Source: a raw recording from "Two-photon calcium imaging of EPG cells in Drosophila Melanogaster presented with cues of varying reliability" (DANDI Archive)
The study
The authors image EPG neurons, the head-direction (compass) cells of the Drosophila central complex, in head-fixed flies walking on an air-supported ball. A bright stripe and/or wind serve as direction cues. The collection was made to ask how cue reliability shapes the head-direction signal and how cues are combined and learned.

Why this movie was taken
It belongs to the stripe-only block before stripe and wind were paired, in adult female fly 47 (60D05/GCaMP7f). In closed loop, the stripe moves with the fly's own turns. Two-photon imaging of the protocerebral bridge, which runs across the frame; each half maps the full circle of directions. GCaMP7f brightens with calcium. Top: fluorescence, mean of 12 planes. Bottom: rise above each pixel's 20th percentile; leftover brain movement also shows there. 183 frames, 0 to 59.5 s, about 0.33 s apart, each averaging 3 volumes; rotated, smoothed, motion-corrected in plane; no bleaching correction; scale not recorded. Ball heading (cumulative degrees): 0 to about 29 by 3 s, about 22 from 12 to 37.5 s, then 32 at 39 s, 55 at 40.5 s, 82 at 46.5 s and about 60 from 48 s. The excerpt was the one with most turning among three random stretches and may be uneventful.

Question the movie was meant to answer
Where along the bridge is EPG activity, and does its position change or stay the same as the fly turns or keeps its heading?

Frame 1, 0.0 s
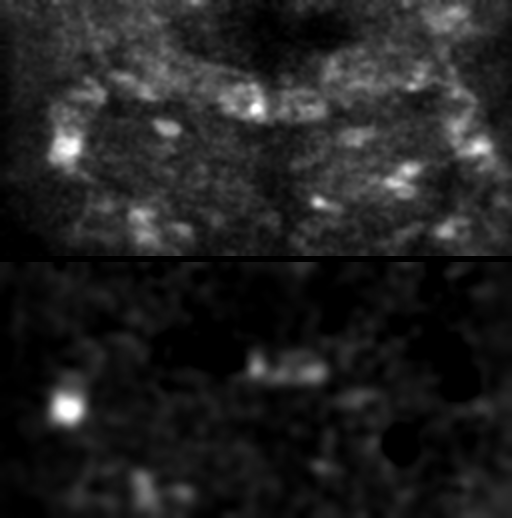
EPG neurons hold the fly's compass. In other work, each one takes input in a wedge of the ring-shaped ellipsoid body and sends an axon to one glomerulus of the protocerebral bridge. Recurrent excitation and broad inhibition keep a single bump of activity on the ring, PEN neurons shift it as the fly turns, and ring neurons tie it to visual cues such as the stripe. Because each bridge half repeats the circle in the same order from end to end, one heading should appear as two bumps, one per half. The test is whether they move together when the fly turns and hold still when it does not. With eight EPG glomeruli per half, one step is about 45°, so the first 29° turn might shift activity by less than a glomerulus.

GCaMP7f already reports a localized bump. Calcium is raised most at the outer tip of one half, and more weakly in the innermost glomeruli, including those of the other half. That pairing fits one heading, since an outer tip maps close to the opposite half's inner end. Slight spread across the midline also fits, because the two ends of each half are neighbours on the circle. The other outer tip is bright in fluorescence but shows little rise, so it is probably baseline signal. Spots below the bridge are probably other labelled neurites or cell bodies.

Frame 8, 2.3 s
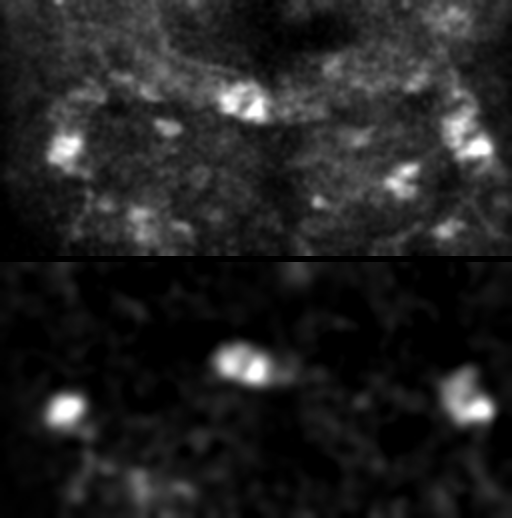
The EPG bump is moving, and both bridge copies shift together in the same direction around the circle. Until 1.6 s activity holds its place, strong at the first outer tip and at the opposite half's innermost glomeruli. By 2.0 s those innermost glomeruli lose calcium while their own half's outer tip switches on, and the inner end of the first half brightens. By 2.3 s both are strong, and the first outer tip has dimmed but still glows.

Neither bump crosses the middle glomeruli. Each instead wraps from one end of its half to the other, a short step on the ring. The lingering tip could be a bump straddling the wrap point, or slow GCaMP decay. Neurites below the bridge stay put, so brain motion is an unlikely cause.

The ball turns from 5° at 1.5 s to 29° at 3 s, just as the bump moves, so turn-driven PEN input probably pushed it. The average of the active directions moves by about 60°, a little over one glomerulus and roughly twice the ball turn, so the bump did more than copy the ball degree for degree.

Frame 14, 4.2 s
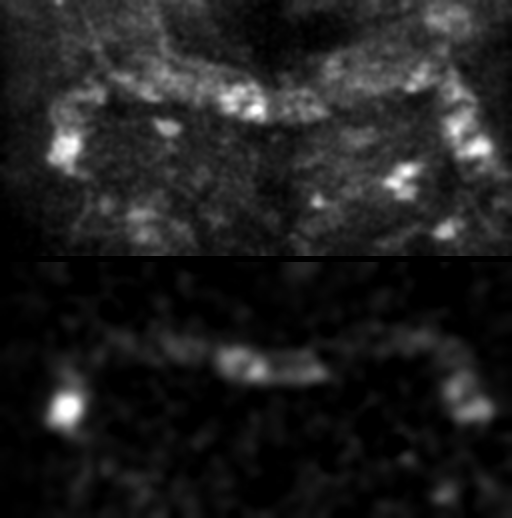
The compass bump holds its new place through 2.9 s, then swings part of the way back to straddle the point where the circle wraps. Until then the first outer tip keeps losing calcium while its half's inner end and the opposite outer tip stay strong. At 3.3 s that first tip brightens sharply and its partner, the opposite innermost glomeruli, faintly returns, as the other pair dims. Reactivation this fast means slow GCaMP decay alone cannot explain the tip's glow; EPG neurons on both sides of the wrap point are taking turns being active.

The swing covers about 20°, half a glomerulus, while the sampled ball heading hardly changes, 29° at 3 s and 28° at 4.5 s. Drift or competition within the ring is therefore likelier than a back-turn, though one too brief to be sampled cannot be excluded.

From 3.6 s weaker calcium spreads outward along the first half, and fainter activity appears in the matching glomeruli of the other half. The bump is briefly broader, so the direction it encodes is less sharply defined. Because the spread appears in both halves it is probably neural, although some spots below the bridge change too.

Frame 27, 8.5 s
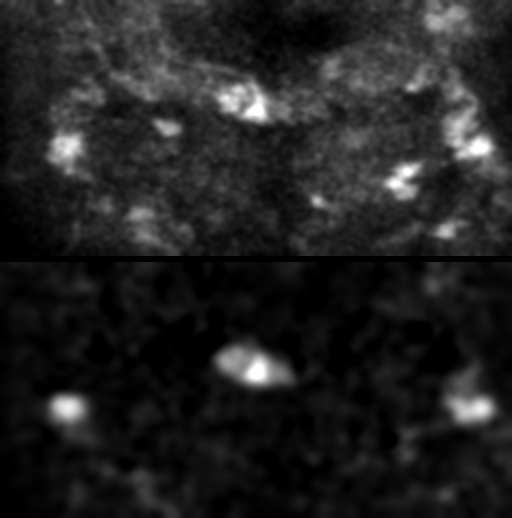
The compass bump stays near the wrap point for most of this interval, then its weight tips to the other side. At 5.6 s it leans briefly back by about 30°: the first outer tip and the opposite half's inner glomeruli dominate, their partners are weak and faint calcium extends along both halves. By 6.5 s this spread has gone, so the broadening was brief; inhibition may have re-sharpened the bump, or tissue may have shifted in depth.

From 6.5 to 7.8 s, EPG neurons hold a fairly steady pattern, led by the first tip. By 8.5 s the first half's inner end and the opposite outer tip brighten together, and calcium leaves most of the opposite inner glomeruli. The first tip remains active, so the bump still straddles the wrap.

This last step has the same direction as the 2.3 s shift but only a third of its size, about 20°. The ball meanwhile turns the other way, from 27° at 7.5 s to 19° at 9 s. PEN input for that turn should have moved the bump back, so drift or competition within the ring is a better explanation than turning, unless a faster turn went unsampled.

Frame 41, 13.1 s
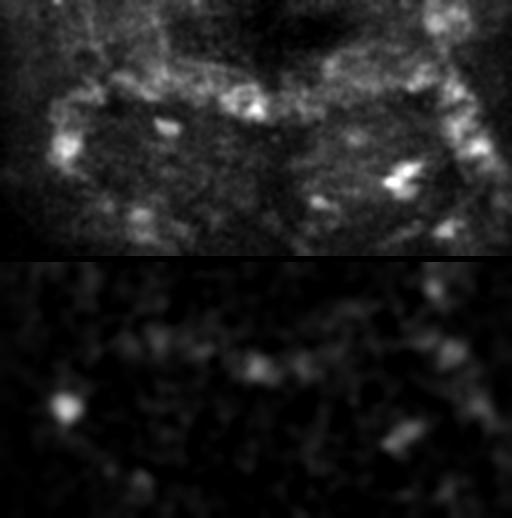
The EPG bump stays at the wrap point but loses strength, so the compass holds its heading with a weakening signal. Through 9.2 s the first outer tip, its half's inner end and the opposite outer tip all carry strong calcium. From 10.1 s all three weaken in place, with a small rebound at 10.8 s. By 13.1 s the first tip is clearly active and its half's inner end moderately so, while faint calcium dots both halves, including glomeruli just inward of the opposite tip.

The steady position fits the ball, which stays at 21 to 22° from 10.5 s. In other work EPG bump amplitude rises with turning speed and with faster walking (PMC5440168), so reduced locomotor drive is a likely cause, though walking speed is not given here. Weaker stripe input or broader, less certain activity is also possible. Bleaching is unlikely to act this fast and unevenly, but neurites below the bridge brighten as it fades, so some of the loss may be a shift in depth. The faint inward patch is too weak to call a bump shift.

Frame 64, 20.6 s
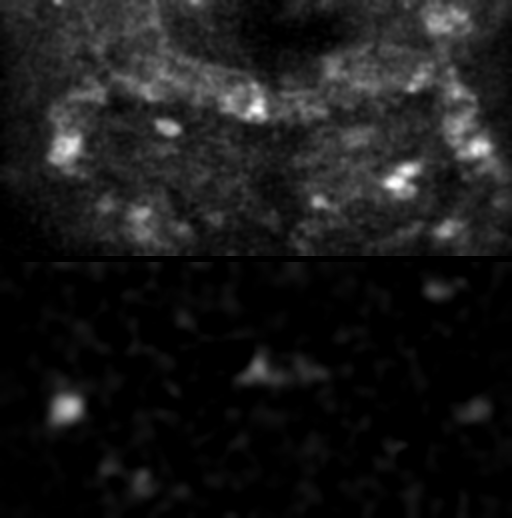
The EPG bump slides back by about one glomerulus and stays there, although the ball does not turn. At 14.4 s the first outer tip dips, leaving the first half's inner end as the clearest activity. The tip recovers by 15.7 s, with that inner end and the opposite outer tip also active. Between 16 and 17 s the balance changes: through 18.3 s calcium favours the first tip and the opposite inner glomeruli, while the other pair falls nearly silent. By 19.3 s both inner ends are active, and at 20.6 s the opposite outer tip faintly returns, so the bump has begun to creep forward again.

The copies in the two halves move together, by about 50° at most, which makes this a real change in the encoded direction rather than noise at one site. With the ball steady at 22°, drift of a weak bump is probably the cause, so the stripe is not holding the bump tightly. The first tip's recovery shows that the earlier weakening was not a steady loss, but the other sites stay weak, consistent with low locomotor drive.

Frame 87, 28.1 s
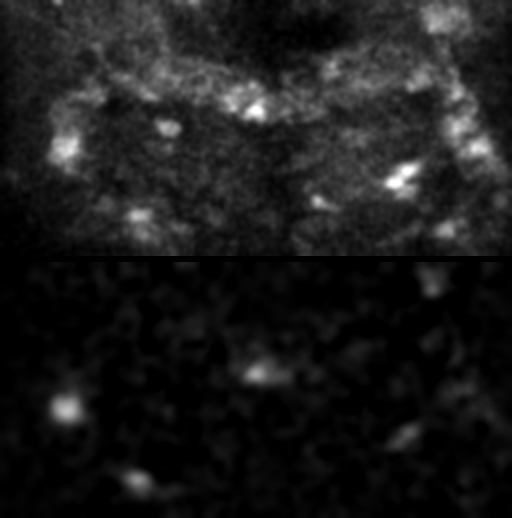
The EPG bump drifts slowly forward, by about 20 to 30° in 7.5 s, while the ball holds near 22°. At first the first outer tip and the inner glomeruli beside the midline share the activity. From about 25 s the opposite inner glomeruli weaken, the first half's inner end strengthens, and the opposite outer tip regains weak calcium. Both halves therefore give the same direction and drift together, back toward the straddle of the wrap point. This undoes much of the backward slide near 17 s.

The first outer tip peaks at 21.9 s, fades almost completely by 27.1 s and recovers in place by 28.1 s. Recurrent excitation probably keeps the bump alive through such dips. Stripe input may be what slowly draws it back, but ring drift alone would look the same, and this recording cannot separate them.

A neurite or cell body below the first half brightens from about 23.5 s, and another structure below the opposite half by 28.1 s. A small depth shift may therefore alter brightness, but it would not easily produce a matched drift in both halves.

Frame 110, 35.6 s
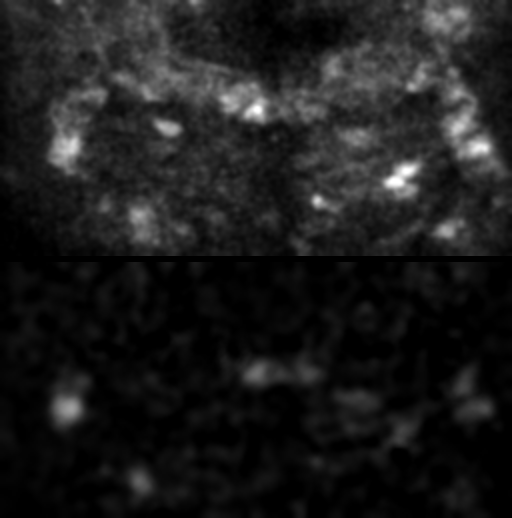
The EPG bump nearly disappears and then re-forms in the same place, so the compass keeps its heading through a drop in activity. From about 30 s the opposite outer tip carries calcium alongside the first half's inner end and the first outer tip, and the two halves agree on the direction.

The first tip stays active through 33.4 s and is nearly silent at 34.0 s, when the first half's inner end and the opposite outer tip still hold calcium. By 34.3 s calcium at all bridge sites is faint. By 35.6 s the first tip and both inner ends recover, with weaker signal at the opposite tip: the familiar straddle of the wrap point.

The ball stays near 22°, so no shift is expected. Reduced locomotor drive could explain the dip, and the stripe or residual activity in the ring may have restored the bump to its old position. Labelled structures below the bridge stay bright in fluorescence, which argues against a gross loss of focus, but patches that brighten there by 35.6 s leave a small depth shift possible.

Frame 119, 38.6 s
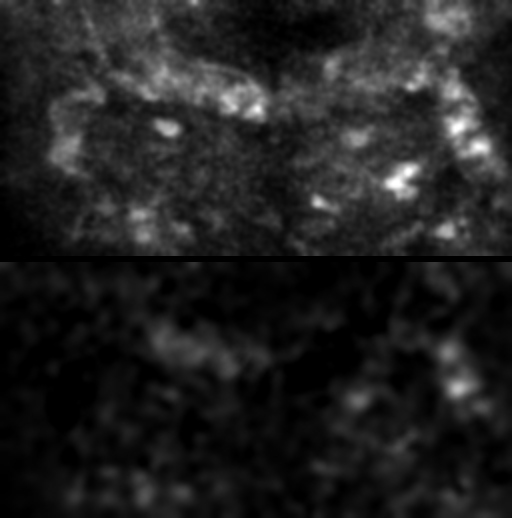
The compass bump leaves the wrap point in a large forward move, by about 90 to 100° within roughly a second. Until 37.6 s EPG neurons hold the old heading weakly, led by the first outer tip and the glomeruli around the midline. At 37.6 to 37.9 s that tip fades as calcium rises near the opposite outer tip. By 38.6 s the first tip and the opposite inner glomeruli are quiet; activity has spread from the first half's inner end toward its middle, and two sites at and just inward of the opposite tip are the strongest.

Both copies thus travel the same way around the circle, in the same direction as the 2.3 s shift, by about two glomeruli. The ball turns with the same sign but only from 23° at 37.5 s to 32° at 39 s, so PEN input may start the move but does not account for its size. The bump is at its weakest here. Other authors have speculated that a low-amplitude bump is less stable and can travel far during small turns (PMC5440168), and that could apply. Structures below the bridge change little at the step, so brain movement would not easily produce this matched shift.

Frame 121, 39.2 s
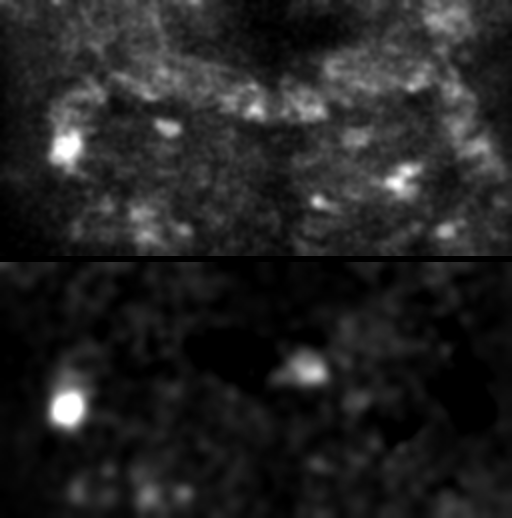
The EPG bump jumps back across the wrap point, beyond the place it held a second and a half earlier, and strengthens sharply. By 38.9 s calcium has largely left the first half's inner-to-middle glomeruli and the opposite outer tip, while the first outer tip and the opposite inner glomeruli rise together. By 39.2 s both copies are compact and strong, the first tip most of all, with weaker activity just inward of it. The first half's inner end and the opposite outer tip are silent, so this is no longer a straddle: the bump sits about one glomerulus behind its 37 s position, close to where it began at 0 s. The matched change in both halves, with little change in the main neurites below, points to a real bump movement.

The short way around the circle reverses the 38.6 s shift, by roughly three glomeruli in one or two frames. The sampled ball heading instead keeps increasing, from 32° at 39 s to 55° at 40.5 s, so the net turn does not explain it. A weak bump may have been replaced by activity re-forming at an older heading, stripe input may have pulled it there, or a brief back-turn went unsampled. The greater strength probably reflects renewed locomotor drive, since in other work EPG amplitude rises with turning.

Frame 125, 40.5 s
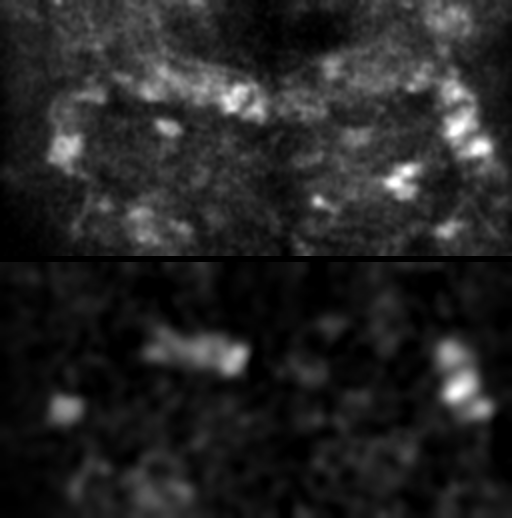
The compass bump makes a fast, large jump in the same direction as at 2.3 and 38.6 s, probably started by a turn. Until 40.2 s EPG neurons hold the first outer tip and the opposite inner glomeruli, slowly weakening. Within one frame, by 40.5 s, the opposite inner glomeruli dim strongly while calcium surges in about three outer glomeruli of their own half and from the first half's inner end toward its middle. The first tip's dimmer glow may be GCaMP decay or an old heading not fully silenced.

The matched change in both copies, with the main neurites below steady, indicates a real shift. The ball turns the same way, from 32° at 39 s to 55° at 40.5 s, which fits PEN input pushing the bump. The average of the active directions moves about 110°, two to three glomeruli, far more than the 23° turn. The step also comes in about 0.3 s without intermediate positions, so it looks less like a bump being pushed along than like activity at one place being exchanged for activity at another. The ring may have held the old position and then let go. The activity is also broad, as a bump still moving might appear.

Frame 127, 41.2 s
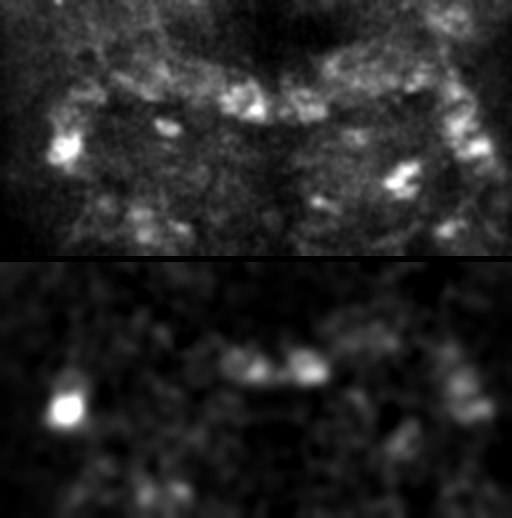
The EPG bump swings back to the wrap point within about 0.7 s, so the large jump was transient and the ring did not settle on a new heading. At 40.9 s the first outer tip and the opposite inner glomeruli regain calcium while the outgoing sites still glow, so two headings are active at once. By 41.2 s the first half's middle glomeruli are nearly silent, the opposite outer ones are dimmer but still active, and the first tip is very strong alongside both inner ends. This matched change, with the main neurites steady, supports a real return of about two glomeruli. Inhibition may have re-sharpened the bump.

The ball hardly changes, 55° at 40.5 s and 58° at 42 s, so the sampled heading gives no reason for a return. A brief back-turn is possible, or an overshoot followed by correction from the stripe. But the stripe moves with the fly and should not by itself restore the old heading. Competition between two headings inside the ring would fit the moment when both were active.

Because the first tip brightens again so quickly, its glow at 40.5 s was probably not only GCaMP decay.

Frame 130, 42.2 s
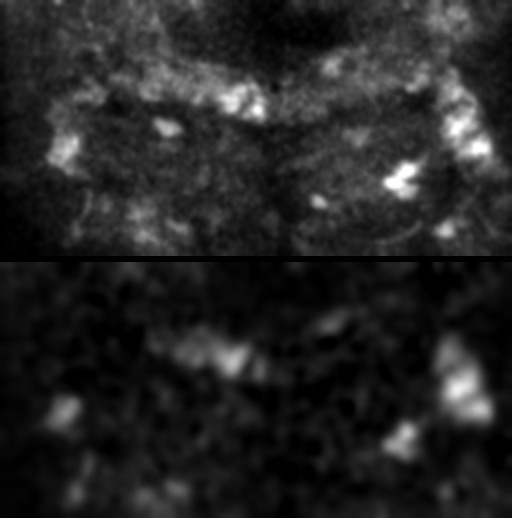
The EPG bump leaves the wrap point again, this time sliding over about a second rather than jumping in one frame. The opposite inner glomeruli lose calcium first and are weak by 41.8 s. The first outer tip fades more slowly, perhaps because its stronger signal takes longer to decay. Meanwhile activity in the first half spreads from the inner end toward the middle, and about three outer glomeruli of the opposite half strengthen. Both copies thus move the same way round the circle, by about 70°, or one to two glomeruli.

This direction matches the 40.5 s jump and the ball, which goes from 55° at 40.5 s through 58° at 42 s to 68° at 43.5 s. PEN input may therefore contribute, but the sampled turn during the slide itself is only a few degrees. The ring may instead be relaxing toward a heading that the earlier turn had already set, with the return at 41.2 s a brief setback.

A structure below the opposite half brightens as the outer glomeruli do. It may be a neurite of active EPG neurons, or a small depth shift may add to the signal there, but that would not easily explain the matched movement.

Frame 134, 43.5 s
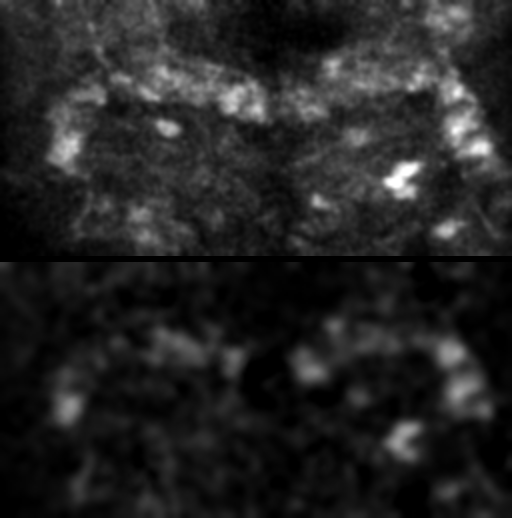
The EPG bump finishes its move away from the wrap point, holds a new position for under a second, then breaks up. By 42.8 s the first outer tip is silent. Activity has spread further toward the first half's middle, and in the opposite half it has edged inward, with the outermost glomerulus dimming as those just inward strengthen. This matched advance of about 30° fits PEN input from a continuing turn, since the ball goes from 58° at 42 s to 68° at 43.5 s.

By 43.5 s these sites have lost much of their calcium, while the first tip and opposite inner glomeruli return together and faint activity runs along both halves. The old heading seems to be reappearing beside the new one instead of the bump sliding back, so the compass is briefly broad and uncertain. A brief pause or reversal of turning, weaker locomotor drive or competition inside the ring could each contribute; walking speed was not given, and a depth shift may add to the spread.

The structure below stays bright as the outer glomeruli fade, which weakens my suggestion that it tracks them.

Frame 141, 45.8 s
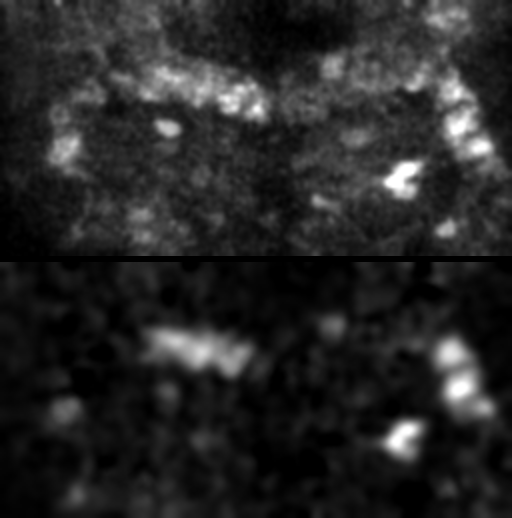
The EPG neurons hold no single heading for almost two seconds, flicker back to the wrap point, then re-form a sharp bump at the advanced position of 42.8 s. From 43.8 to 45.1 s calcium is shared across the first outer tip, the first half's inner-to-middle glomeruli and much of the opposite half. The total across the bridge hardly falls, so activity is spread out rather than lost, and no heading dominates. At 45.4 s the first tip and inner end surge, with a weaker rise in the opposite innermost glomeruli. By 45.8 s the tip has dimmed and the opposite inner glomeruli are quiet, while the first half's inner-to-middle glomeruli and two sites just inward of the opposite tip are strong.

The ball turns back during the spread, from 68° at 43.5 s to 57° at 45 s, then forward to 82° at 46.5 s. Opposite PEN drives, first one way and then the other, could therefore favour the old heading and then the new one, and broad inhibition would silence the losing sites. The steps are much larger than the turns, about 65° between 45.4 and 45.8 s, so competition within the ring probably amplifies them. The structure below the opposite half stays bright, but a depth shift would not easily redistribute activity in both halves this way.

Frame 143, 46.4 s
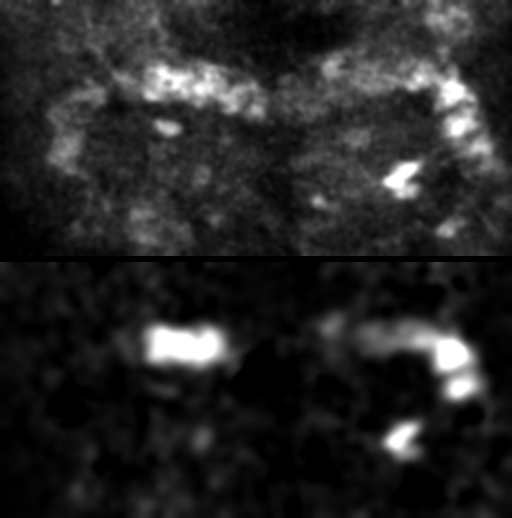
The EPG bump now slides further around the circle as one strong, well-defined peak, as expected of a compass following a continuing turn. From 45.8 to 46.4 s, calcium leaves the first half's inner end and builds in its middle glomeruli. In the opposite half the outermost glomerulus goes quiet, the peak passes to the glomerulus at the bend, and weaker activity spreads ahead of it toward the midline. The first outer tip falls silent, so the old heading no longer competes.

Both copies move together by about 40°, one glomerulus, in the direction the ball turns, from 57° at 45 s to 82° at 46.5 s. PEN input probably drives this, and faster movement could explain the higher calcium. Since its straddle of the wrap point at 37 s the bump has gone nearly three glomeruli (about 130°), against 59° of ball turn. The direction matches, but the bump has moved about twice as far as the ball, so their offset has not stayed constant.

The structure below the opposite half stays about equally bright, so a depth shift is an unlikely cause.

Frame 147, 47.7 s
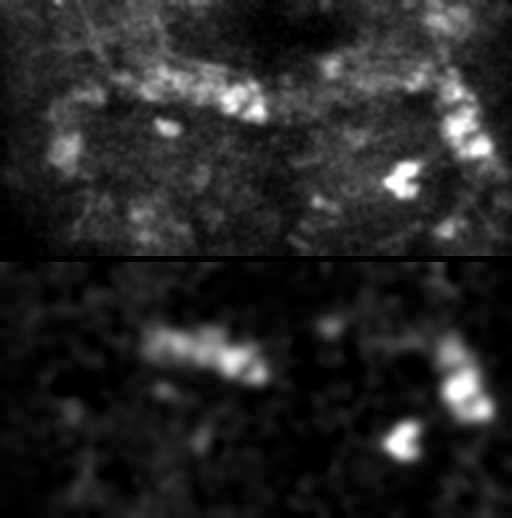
The EPG bump stops advancing and then reverses, as a compass should when the fly turns back. Through 47.1 s EPG neurons hold the advanced heading: the first half's middle glomeruli and the opposite half's bend stay strong, with activity reaching further toward the midline as the glomerulus outside the bend dims. By 47.4 s this leading edge weakens and that outer glomerulus brightens again. Most of the retreat then comes in one frame: by 47.7 s the strongest calcium is at the first half's inner end and in the two outermost glomeruli of the opposite half, while the vacated sites keep a weaker glow, probably GCaMP decay.

Both copies travel back together by about 65 to 70°, one to two glomeruli. The ball also reverses, from 82° at 46.5 s to 62° at 48 s, so PEN input for the opposite turn probably drives this. The bump has now followed the direction of the ball's forward turn and of its return, which ties it more convincingly to turning than the earlier swings did, but again by two to three times the angle. The first outer tip stays nearly quiet, so the bump has not returned to its old straddle of the wrap point.

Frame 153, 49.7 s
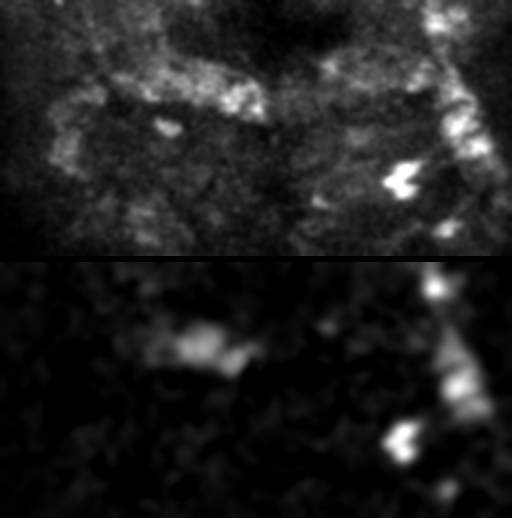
The EPG bump settles near its retreated position and holds within about one glomerulus while weakening, as expected of a compass whose fly has stopped net turning near 60°. Through 48.4 s calcium stays highest at the first half's inner end and in the two outermost glomeruli of the opposite half. The first half's middle glow fades meanwhile, which fits GCaMP decay after the reversal.

From 48.7 to 49.4 s both copies creep forward again: the first half's innermost calcium falls and its weight shifts toward the middle, while the opposite outermost glomerulus dims and the one nearer the bend brightens. By 49.7 s the opposite half partly reverses this. Small fly movements or drift in the ring could explain it. The old wrap-point heading does not return.

Reduced locomotor drive probably lowers the signal, though walking speed is not given. A structure above the opposite half's bend brightens steadily, perhaps labelled neurites or cell bodies, and another brightens below, so a depth shift may contribute.

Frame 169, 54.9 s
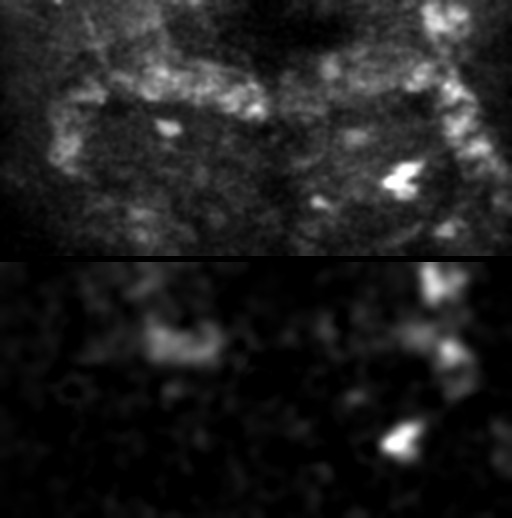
The EPG bump weakens while holding its place for about three and a half seconds, then drifts onward by half a glomerulus, with the ball still near 60°. Until about 53.3 s its position is steady. In the opposite half, the outermost glomerulus keeps weak calcium until about 53 s and is gone by 54.9 s, while its neighbour declines more gradually. By 54.9 s the glomerulus at the bend leads, with fainter calcium just inward of it. In the first half, the inner end keeps weak calcium until about 53.3 s, then goes quiet, leaving a dim peak toward the middle.

Both copies move the same way, by about 20 to 30° in the last second and a half, more slowly than the turn-linked shifts. With no net ball turn, drift of a weak bump is likely, so the stripe may be anchoring it only loosely. The fall in calcium could reflect reduced locomotor drive. The neurite below changes shape, so a small depth shift may contribute, though it would not easily produce matched movement.

